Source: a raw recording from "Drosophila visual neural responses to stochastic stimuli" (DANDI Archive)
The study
The authors altered ion channel expression in single cell types of the fruit fly motion-detection circuit, to ask how input timing sets the speed tuning of the direction-selective cells T4 (light edges) and T5 (dark edges).

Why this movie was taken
It is one of many recordings from control and manipulated flies, not chosen for what it shows. Going by its label (T4T5_GC6f_Mi4), this female is a genetic control: Mi4 driver, no manipulation. T4 and T5 carry GCaMP6f, brighter as calcium rises; two-photon imaging (930 nm) of the optic lobe in the living fly. Left: fluorescence, fixed contrast. Right: dF/F against each pixel's 25th percentile in the clip, black -39.5%, white +505.9%, dim pixels damped. The clip is raw frames 1-780 of 12762, four averaged per frame (about 0.31 s each), 0 to 59.69 s, assuming 13 Hz (a header says 3 Hz, taken to be an error). Scale and the stimulus shown are not recorded. Frames appear already motion-corrected, so black margins and jumps may occur; bleaching is uncorrected. Stripes or uniform flicker are probably stray stimulus light. Orientation may be rotated or mirrored.

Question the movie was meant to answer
Does T4 and T5 calcium change during this session in a control fly, and if so, when and where?

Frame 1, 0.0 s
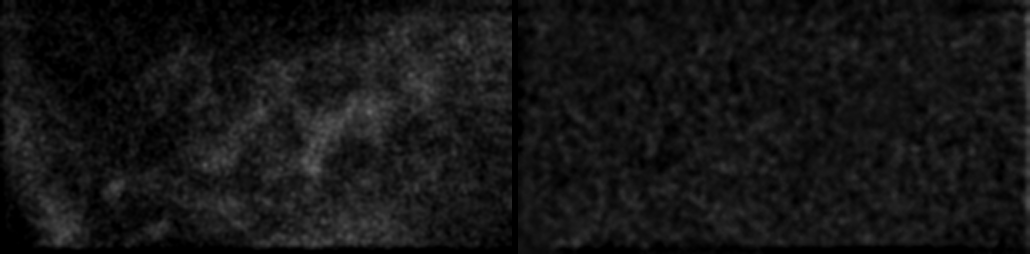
T4 and T5 are the fly's first strongly direction-selective motion neurons, and in this frame they sit near calcium baseline. From other work, T4 dendrites in medulla layer 10 gather input about light edges, while T5 dendrites in the first lobula layer gather input about dark edges. Each compares signals from neighbouring points in visual space that arrive with different timing, and sends its axon to one of four lobula plate layers, sorted by preferred direction. Mi4, a GABAergic T4 input, supplies slow inhibition on one side of the dendrite. The study alters channels in such inputs to test whether their timing sets speed tuning; this fly carries the Mi4 driver alone, so its circuit should be intact.

GCaMP6f is dim when calcium is low, and here it only faintly outlines a branching oblique band of neuropil in mid-field and weaker tissue around it. These are probably packed T4/T5 processes, but I cannot assign them to lobula plate, lobula or medulla, nor tell T4 from T5. The dF/F map is low and grainy throughout, with no patch matching the neuropil, so no coordinated response stands out. Brighter resting bands may simply hold more indicator or more membrane, rather than more active cells.

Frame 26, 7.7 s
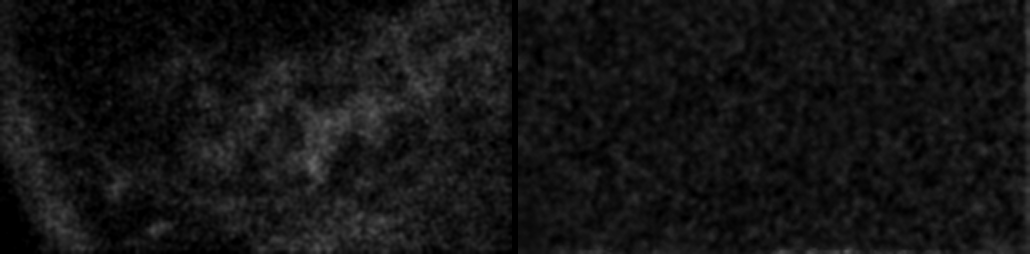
T4/T5 processes have one brief, weak calcium rise at the very start, peaking near 0.6 s, and then stay near baseline to 7.7 s. It is widespread: the lower arm of the main oblique band roughly doubles above local background, the core rises by about 70%, and the flank, side tissue and upper extension by 40-50%. A thin branched process below the band stands out in dF/F between 0.6 and 1.2 s. Most of the signal has gone by 2.5 s, a decline over one to two seconds, somewhat slower than GCaMP6f usually needs once calcium is cleared, so drive probably tapered rather than stopped.

Unlabelled tissue brightens only slightly, so stray light cannot account for it. A response to the start of the recording is plausible, either to the screen or to the imaging laser becoming visible to the fly, but the stimulus record is missing and this is a guess. A small shift in focus may add to the sharpness of the thin process. I cannot say whether T4 or T5 responded. The quiet that follows suggests little effective drive, or responses below the noise.

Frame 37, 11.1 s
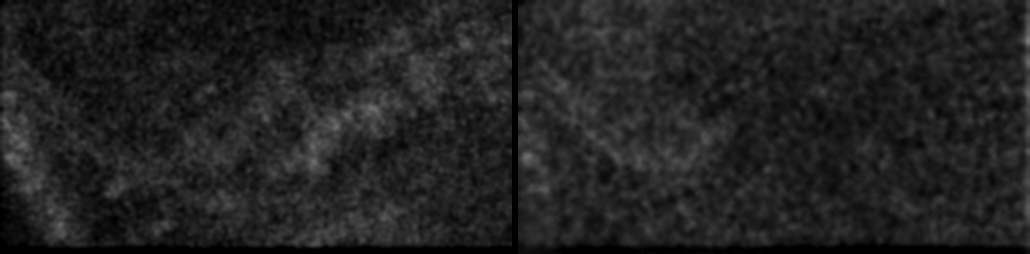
The main T4/T5 neuropil gives no clear calcium response over this interval, but the fly's surroundings are probably changing. From about 9.2 s the signal climbs steadily in unlabelled as well as labelled tissue, up to 11.1 s. Calcium should appear only where T4/T5 membrane is present, so stray stimulus light is the likelier cause, and the screen is probably getting brighter over these two seconds.

Against this rise, a small oblique streak beside the bright outer band appears weakly at 9.2 s, fades and returns at 10.5 s. By 11.1 s it has become a faint bent strip reaching toward the main neuropil, and part of the outer band is about 50% brighter above local background. The shifting margins show slight movement, but the small profiles near the outer band stay almost in place, so a change of imaging plane is not the obvious explanation. A local rise in T4/T5 calcium probably contributes, perhaps as something bright enters the part of visual space these cells view. The signal is still too weak to be certain.

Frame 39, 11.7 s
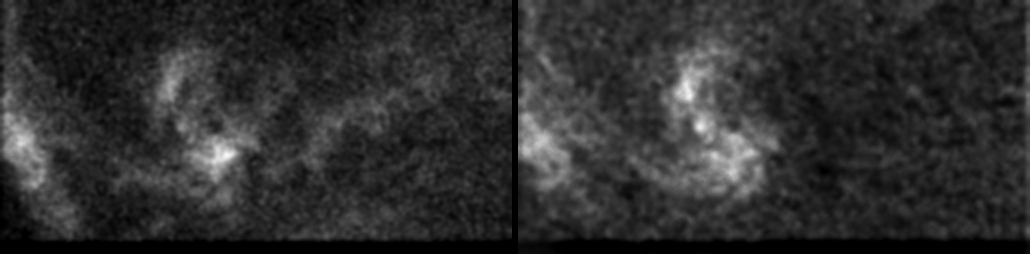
T4/T5 processes beside the main neuropil now give the strongest calcium signal so far, and the outer band rises with them. Tissue that was almost dark at 11.1 s shows separate weak patches at 11.4 s, which by 11.7 s are a bright, curved, uneven strip, three to four times above its resting level. The outer band follows a similar course and is about threefold up. Meanwhile the main oblique band does not rise and looks slightly dimmer, so the change is not a gain in light or a response shared by all T4/T5 cells.

The stray light in unlabelled tissue has just stopped climbing, so this local burst comes at the end of a brightening of the scene. A rise over about 0.6 s suits GCaMP6f in processes driven together, for example those sharing a patch of visual space or a preferred direction. The lower margin widens, so the brain is moving a little, and this could add to the change in outline. But the small profiles near the outer band shift only slightly, and movement would not be expected to raise both places several-fold. I favour calcium.

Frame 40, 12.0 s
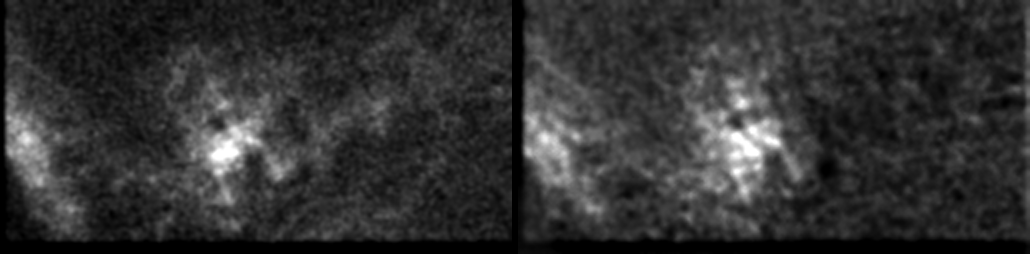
T4/T5 activity beside the main neuropil is moving through the tissue, from processes that were excited 0.3 s ago to their neighbours nearer the main band. The upper arm of the curved strip, about fourfold up at 11.7 s, has fallen to near onefold, while the lower part has strengthened to nearly fivefold and become a compact cluster of patches. Beside it, toward the main band, a short branch with a thin straight extension has appeared.

This is not calcium spreading inside one cell. It is better explained by one group of processes losing drive as the next gains it, which GCaMP6f can follow on this timescale, and a feature crossing retinotopically ordered cells would do this. The brain is still moving, since the lower margin is at its widest, so some of the change in outline may be displacement. A small dark gap, perhaps an unlabelled neurite or trachea, stays in nearly the same place, which limits how much. Just beyond the branch, dF/F is darker than its surroundings, consistent with a slight shift of labelled tissue there. The outer band is still rising.

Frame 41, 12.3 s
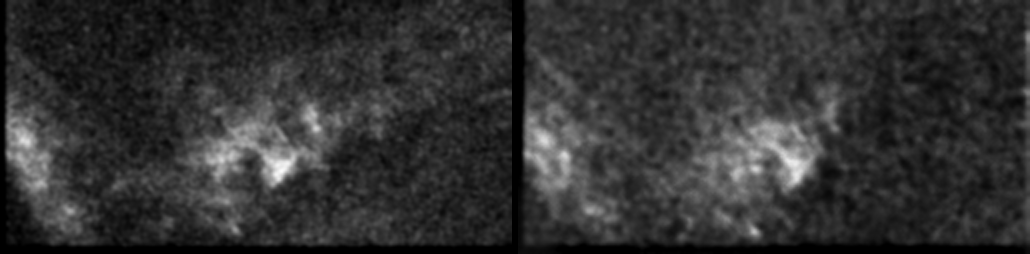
T4/T5 activity continues its step-by-step shift toward the main neuropil. The compact cluster that was brightest at 12.0 s has lost much of its signal, and the brightness now runs along an arched strip ending in a wedge, where the short branch lay. The wedge is the most strongly excited part, more than fourfold above rest and twice its level 0.3 s earlier. A separate small profile has appeared nearer the main band, whose lower arm is just beginning to rise.

Each place brightens and then fades as the next one along takes over, always in the same direction. A visual edge sweeping across retinotopically ordered T4/T5 cells would move activity in this way. A tilted sheet of neuropil sliding through focus could also shift its bright cross-section, but the small dark gap remains faintly in place and the margins are returning toward their earlier position while the signal keeps advancing. Movement may still redraw some outlines. The outer band stays bright and has only just passed its peak.

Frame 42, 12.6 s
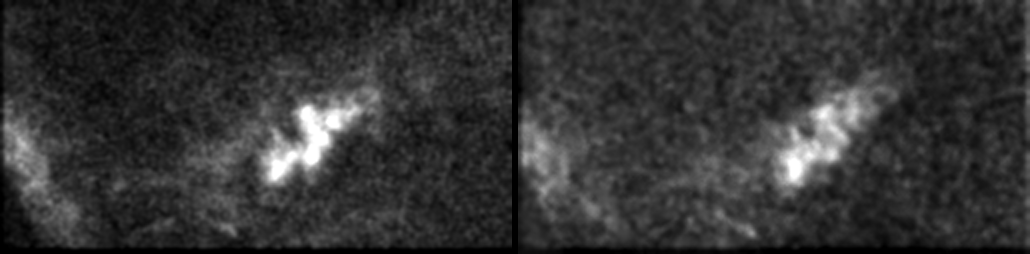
T4/T5 activity has reached the main neuropil, where processes along its oblique course now give the strongest signal so far. Within about 0.3 s a chain of bright, lobed patches has appeared there. The lowest patch is the most excited, nearly sixfold above rest, the arm beside it is about threefold up and the core is only starting to rise. Meanwhile the arched strip behind it has lost half its signal and the outer band has dimmed. Stray light has been steady since about 11.4 s, so neither it nor a general gain in brightness can explain the change.

The gradient along the band, strongest at the end nearest the side tissue, is what a sweep arriving from there should produce. Neighbouring T4/T5 cells excited together would probably look like this, the lobes perhaps being clustered dendrites or terminals. The optic lobe neuropils are retinotopic (PMC5582866), so neighbouring tissue views neighbouring parts of the scene. Slight movement persists at the margins, but resting indicator alone would not make the band this bright.

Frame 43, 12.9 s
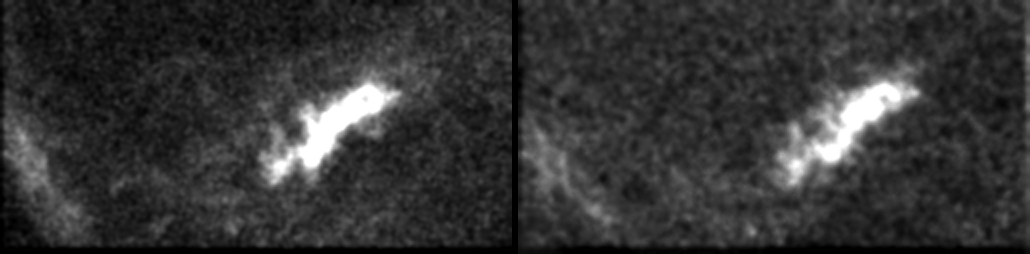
T4/T5 processes toward the upper end of the main oblique neuropil are now the most strongly excited, as activity advances along the band. In about 0.3 s the core has gone from moderate to saturating the dF/F scale, while the lowest patch and a lobe on the inner flank have dimmed. Landmarks largely hold: the lowest patch, the dark notch above it and a small hole in the dF/F signal near the upper end stay in nearly the same places. Some lobes are fading roughly where they stood, as expected when calcium falls in cells that remain in the plane.

This continues the direction of travel seen since 11.4 s, from the side tissue to the lower end of the band and then up along it. T4/T5 cells are retinotopically ordered, so an edge crossing the visual field could excite neighbours in turn, although there is no stimulus record to confirm it. The outer band has fallen by about a fifth since 12.6 s, in a decline under way since its peak at 12.0 s, which also argues against a global gain in light. Slight movement could still contribute, since the outline is not identical.

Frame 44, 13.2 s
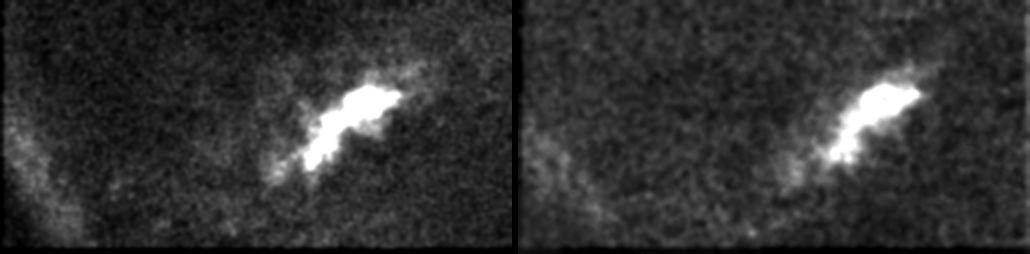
T4/T5 processes at the upper end of the main neuropil are still being recruited while those below and on the inner flank lose calcium, as activity keeps moving along the band. The upper strip broadens in dF/F, and the tip beyond it, only moderately bright at 12.9 s, now saturates in place. The inner-flank lobes fall nearly to background and the lowest outlying patch loses about half its signal roughly where it stood, a drop fast enough for GCaMP6f once drive stops.

The small hole near the upper end holds its position but has almost filled in, so the tissue there is active and takes part in the response.

Successive steps in the same direction suit retinotopic neighbours excited in turn, perhaps by a moving edge, though the stimulus is unknown. The outer band continues to dim, steadily and without a change of position, as calcium clearance would predict. The lower bright patch has split into two lobes, which may reflect unequal loss of calcium in neighbouring processes or a slight movement. Saturation hides whether the peak is still rising.

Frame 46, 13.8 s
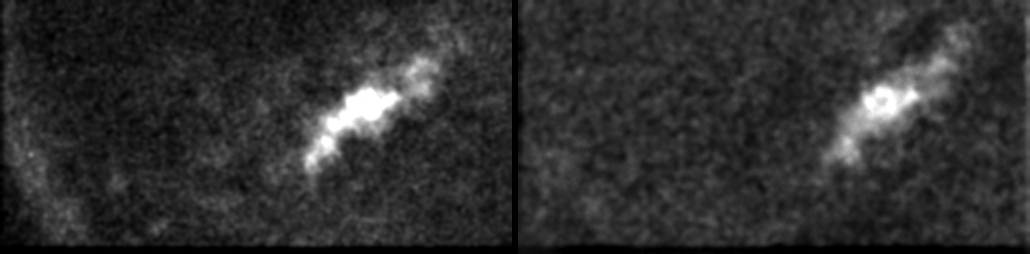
T4/T5 processes along the main neuropil are now clearing calcium, beginning at the lower end, while those beyond the upper end are weakly recruited. The lower arm fades first and the core stays saturated to 13.5 s, then shrinks by 13.8 s. Beyond it, a lobed extension brightens at each step and lengthens, reaching nearly twofold above rest. The arm and core dim roughly where they stood, as calcium loss predicts, and a decline over several hundred milliseconds suits GCaMP6f after drive weakens.

Activity has therefore travelled in one direction for about 2.5 s, from the side tissue near the outer band, through the lower end of the main band, to its upper extension. That is consistent with retinotopic neighbours excited in turn. The extension is much weaker than the core, so those cells may be less strongly driven.

The small hole reappears in dF/F in the middle of the core, yet its fluorescence there is bright. Higher resting fluorescence would lower its relative change, so the hole need not mean less activity.

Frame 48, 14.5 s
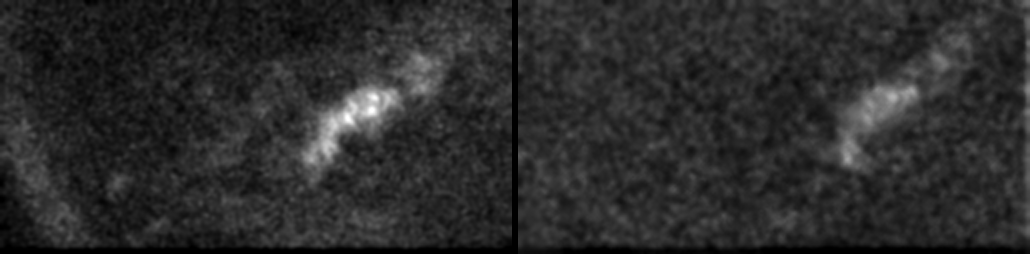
T4/T5 processes along the main neuropil are now mostly clearing calcium, with the steepest loss in the core, which had been the most strongly excited part. Its saturated dF/F falls to a moderate level by 14.2 s and then declines more slowly, while its outline and pointed upper tip stay nearly in place. A fast-then-slower fall without redrawn edges suits calcium removal and GCaMP6f decay better than tissue leaving focus.

The extension beyond the core holds, with one lobe slightly stronger at 14.2 s, then dims by 14.5 s, and no tissue further along lights up. This later peak fits a last step of activity along retinotopic neighbours. However, the lower arm, which began fading first, still holds a weak signal as the extension dims, so the decline is not a clean wave. Continued weak drive there, or slight movement that reshapes the lower tip, could explain this.

The hole in the core fades as its surroundings fall, so it probably marked a smaller relative rise.

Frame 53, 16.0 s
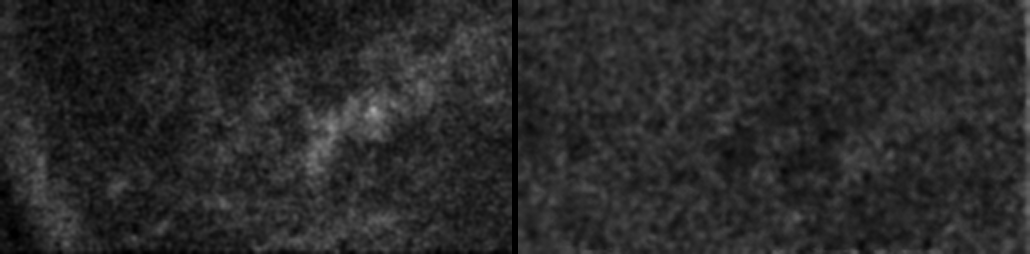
T4/T5 processes in the main neuropil have nearly finished clearing calcium, ending the response that began beside the band near 11.1-11.4 s and reached it at about 12.6 s. The dF/F signal is weak by 15.1 s and almost gone by 15.4 s, yet the bent arm and core remain recognisable in fluorescence. Because the labelled tissue is still in the plane, calcium loss explains this decline better than loss of focus, although small margin shifts show slight movement.

The extension looks first to vanish from dF/F, by about 14.8 s, but above background it fades alongside the arm, and both keep a trace to 16.0 s. Its small peak simply reaches the noise sooner. The core falls by about two-thirds each second, slower than GCaMP6f decay usually needs, so drive or calcium removal probably tapered gradually, or a large calcium load took longer to clear.

DF/F across the whole field, including nearly unlabelled tissue, remains well above its level before 9 s. Stray light therefore stays on after the T4/T5 response has ended: these cells answered the change in the scene rather than its lasting brightness.

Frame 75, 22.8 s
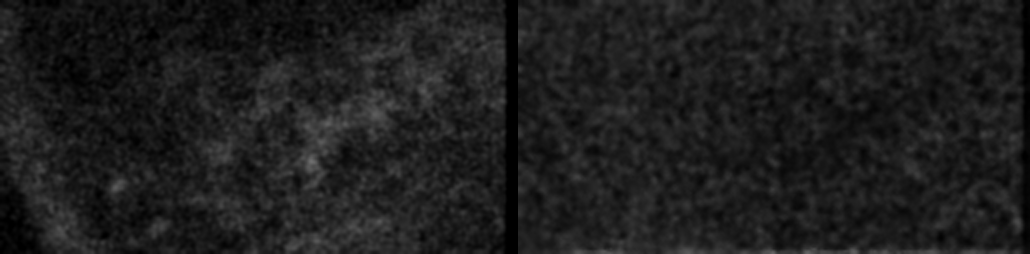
T4/T5 processes in the main neuropil stay near calcium baseline after their response, even though the stray light stays on until about 21.5 s. Steady light alone evidently gives them little drive, as expected of motion-sensitive cells that answer change. From about 21.5 s the stray light begins to fall across the whole field, so the scene is probably darkening.

The exception is a thin forked process below the lower arm, which brightens in fluorescence and dF/F from about 21.2 s and is gone by 22.5 s. It comes and goes close to the start of the darkening, while the small profiles near the outer band stay in place, so a few processes may have been briefly active. The margins shift slightly around then, so movement bringing it into focus is not excluded.

The resting band's own fluorescence, above local background, does not change through this interval. It looks more diffuse while the stray light is on because a veil is added to labelled and unlabelled tissue alike, and its dimming by 22.8 s follows the loss of that veil rather than bleaching, calcium loss or drift in depth.

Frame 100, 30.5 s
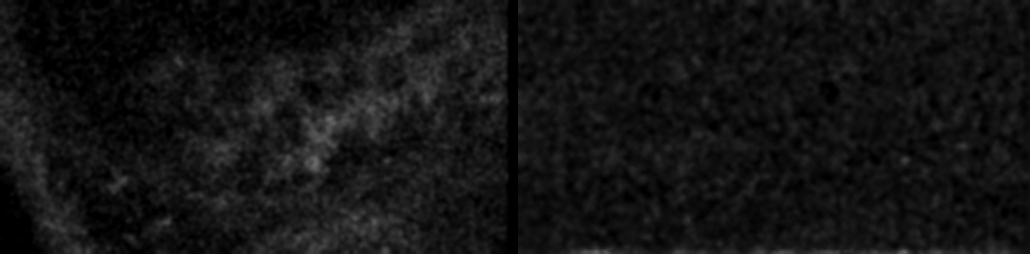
T4/T5 processes go through a second, weaker calcium response that starts beside the main neuropil, travels to it and then clears. A small process near the outer band brightens at 23.1 s, a branched cluster beside it by 23.7 s, together with a thin oblique process below, and activity then crosses the tissue between at 24.3-24.6 s. The lower end of the main band peaks at 24.9-25.2 s as two joined lobes, without saturating dF/F, and the core hardly rises. By 26.5 s the band is near baseline, and it stays quiet to 30.5 s.

The small profiles near the outer band hold in place as activity changes sites, favouring calcium over refocusing. This repeats the order of the first response, so retinotopic neighbours were probably excited in turn in the same direction.

The light, however, is changing the other way: stray light falls from 21.5 to about 25.5 s, whereas it rose before the first response. T5 responds selectively to darkening edges and T4 to brightening ones (PMC5582866), so T5 probably carries this sweep. The outer band, which rose strongly when light increased, stays silent. It may hold T4 dendrites, but that is a guess.

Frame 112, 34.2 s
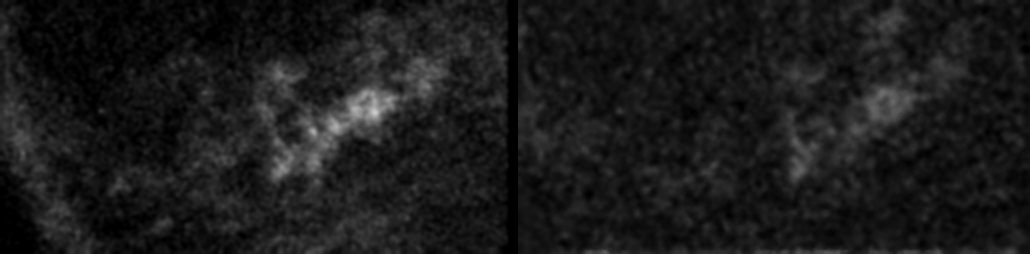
T4/T5 processes begin a third calcium response after nearly 7 s of quiet, and most of the main neuropil is recruited within about 0.6 s. At 33.5 s a patch beyond the upper end of the main band rises most, with a weaker rise in and near the outer band. The core and upper extension follow at 33.8 s, and by 34.2 s the core, the lower tip and a lobe on the inner flank are all active, though dF/F stays well below saturation. The core and the bent arm brighten where their resting outlines already lay and the small profiles near the outer band stay in place, so calcium is the best explanation. The main band rises far more than the outer band, arguing against a global light gain.

Tissue at the upper end now leads and the lower tip follows, opposite to the first two responses, in which activity entered from the side tissue near the outer band. An edge moving the other way across the visual field would probably do this. Stray light is just beginning to climb again, so the scene is probably brightening, as in the first response, which would favour T4.

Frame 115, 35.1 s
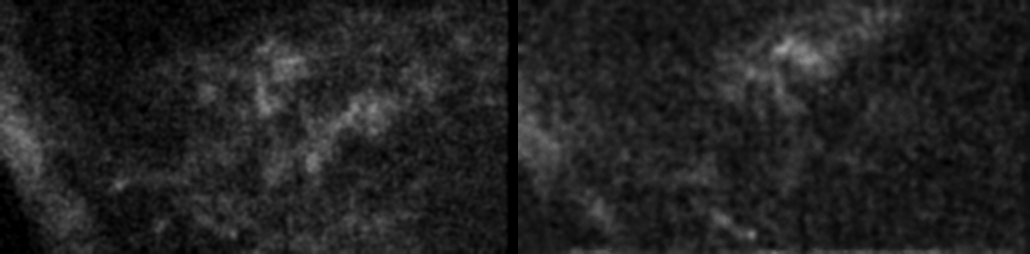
T4/T5 processes in the main neuropil finish their third response, and activity passes to tissue along its inner flank. The core and arm peak at 34.5 s and are down to about a quarter of that by 35.1 s, a 0.6 s decline that suits GCaMP6f after drive stops. Meanwhile the flank lobe and weak patches toward the upper end strengthen and join by 34.8 s into a strip beside the main band. By 35.1 s the strip is brightest at the lobe, and the outer band has also risen, to more than twice its resting level. Thin processes between the two brighten as well.

The order is the reverse of the earlier responses, where side tissue led. An edge moving in the opposite direction over a retinotopic map would explain that, and the two strips could also be layers preferring different directions, driven in turn, but the layers are not identified. The small profiles near the outer band stay almost in place, so movement contributes little.

The core's hole returns at 34.5 s, but fluorescence there now also looks dimmer than its rim, so high resting fluorescence may not fully explain it.

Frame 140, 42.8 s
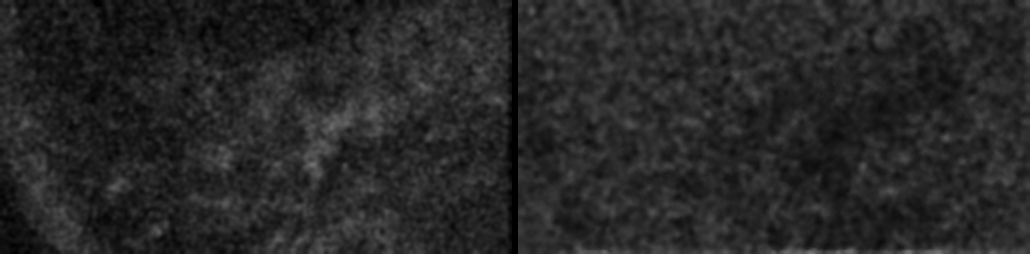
T4/T5 activity passes from the inner flank on toward the outer band, completing the third response, and the tissue then stays near baseline to 42.8 s. At 35.4 s a cluster at the far end of the flank gives the strongest dF/F of this response, and the outer band peaks with it at about 2.4 times rest. Activity reaches the tissue near the outer band at 35.7 s, leaves a weak patch at 36.3 s and is gone there by 36.6 s, while the outer band itself fades more slowly. This order is opposite to that of the first two responses, as for an edge travelling the other way. The main band stays visible in fluorescence, so its silence is not loss of the tissue from the plane.

The outer band has now risen in both responses that came with increasing stray light and not in the one that came with decreasing light. That would suit T4 dendrites in the medulla, but the anatomy is not confirmed.

Stray light climbs until about 38 s and then stays on without driving a response. The diffuse look of the band at 42.8 s, and its dF/F slightly below its surroundings, fit this added veil, which raises dF/F most where resting fluorescence is low.

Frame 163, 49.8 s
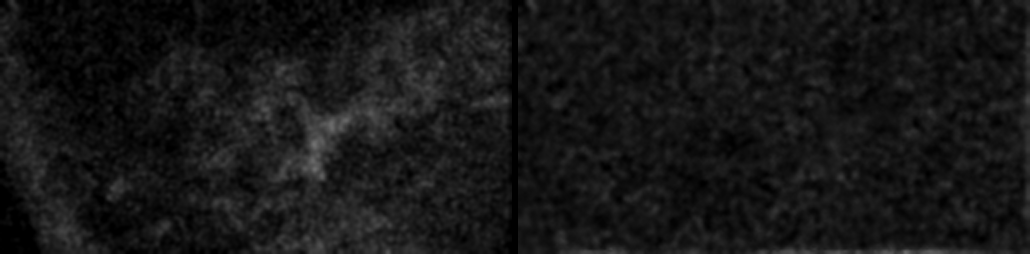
T4/T5 processes produce a fourth brief calcium response, mainly beside the main neuropil, and it travels in the same direction as the third. After quiet to 45.5 s, a thin forked process above the band's upper extension rises from 45.8 s and lasts to about 46.5 s. A lobed strip on the flank facing the outer band follows at 47.1 s and peaks at 47.4 s, about threefold above local background, and weaker activity reaches tissue nearer the outer band at 48.0-48.3 s. All of it is gone by 48.9 s. The main band takes part only weakly: its lower arm rises by about 80% at 47.1 s and the core by about a third, with outlines unchanged. The small profiles near the outer band stay in place, so calcium in successive groups of processes explains this better than refocusing.

Stray light falls from about 46.5 s to 50.5 s, so the scene is probably darkening, which would favour T5. The outer band stays silent, as it did during the earlier fall in light. By 49.8 s dF/F has dropped everywhere, even in nearly unlabelled tissue, and the band stands out more sharply because that veil of light has gone, rather than through inhibition.

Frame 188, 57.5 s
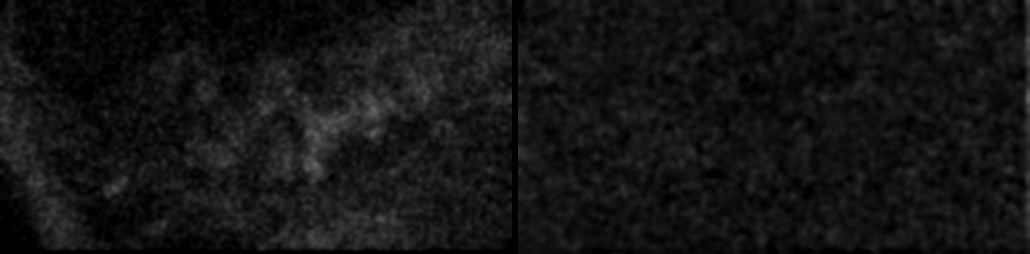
T4/T5 processes stay close to calcium baseline throughout this interval, with no fifth response by 57.5 s. A slight excess in the lower arm, about a quarter above rest, ends by 50.5 s. The bent main band, its upper extension, the outer band and a small profile beside it all remain recognisable in fluorescence, yet none then rises clearly in dF/F. The labelled tissue is therefore still largely in the plane, and the silence probably means little effective drive, or responses too weak to resolve. The brightening along the shifting margins is movement bringing in tissue edges rather than calcium. The band becomes slightly more beaded and its lower arm thinner, which fits small movements without activity.

The generally low dF/F seen at 49.8 s persists, in nearly unlabelled tissue as well as in the band. That still suits a loss of background light better than inhibition, which should act only where T4/T5 membrane is present. With the scene probably dark and unchanging, quiet is what motion-sensitive cells should show. Bleaching may contribute a little, but would mainly dim the labelled bands.

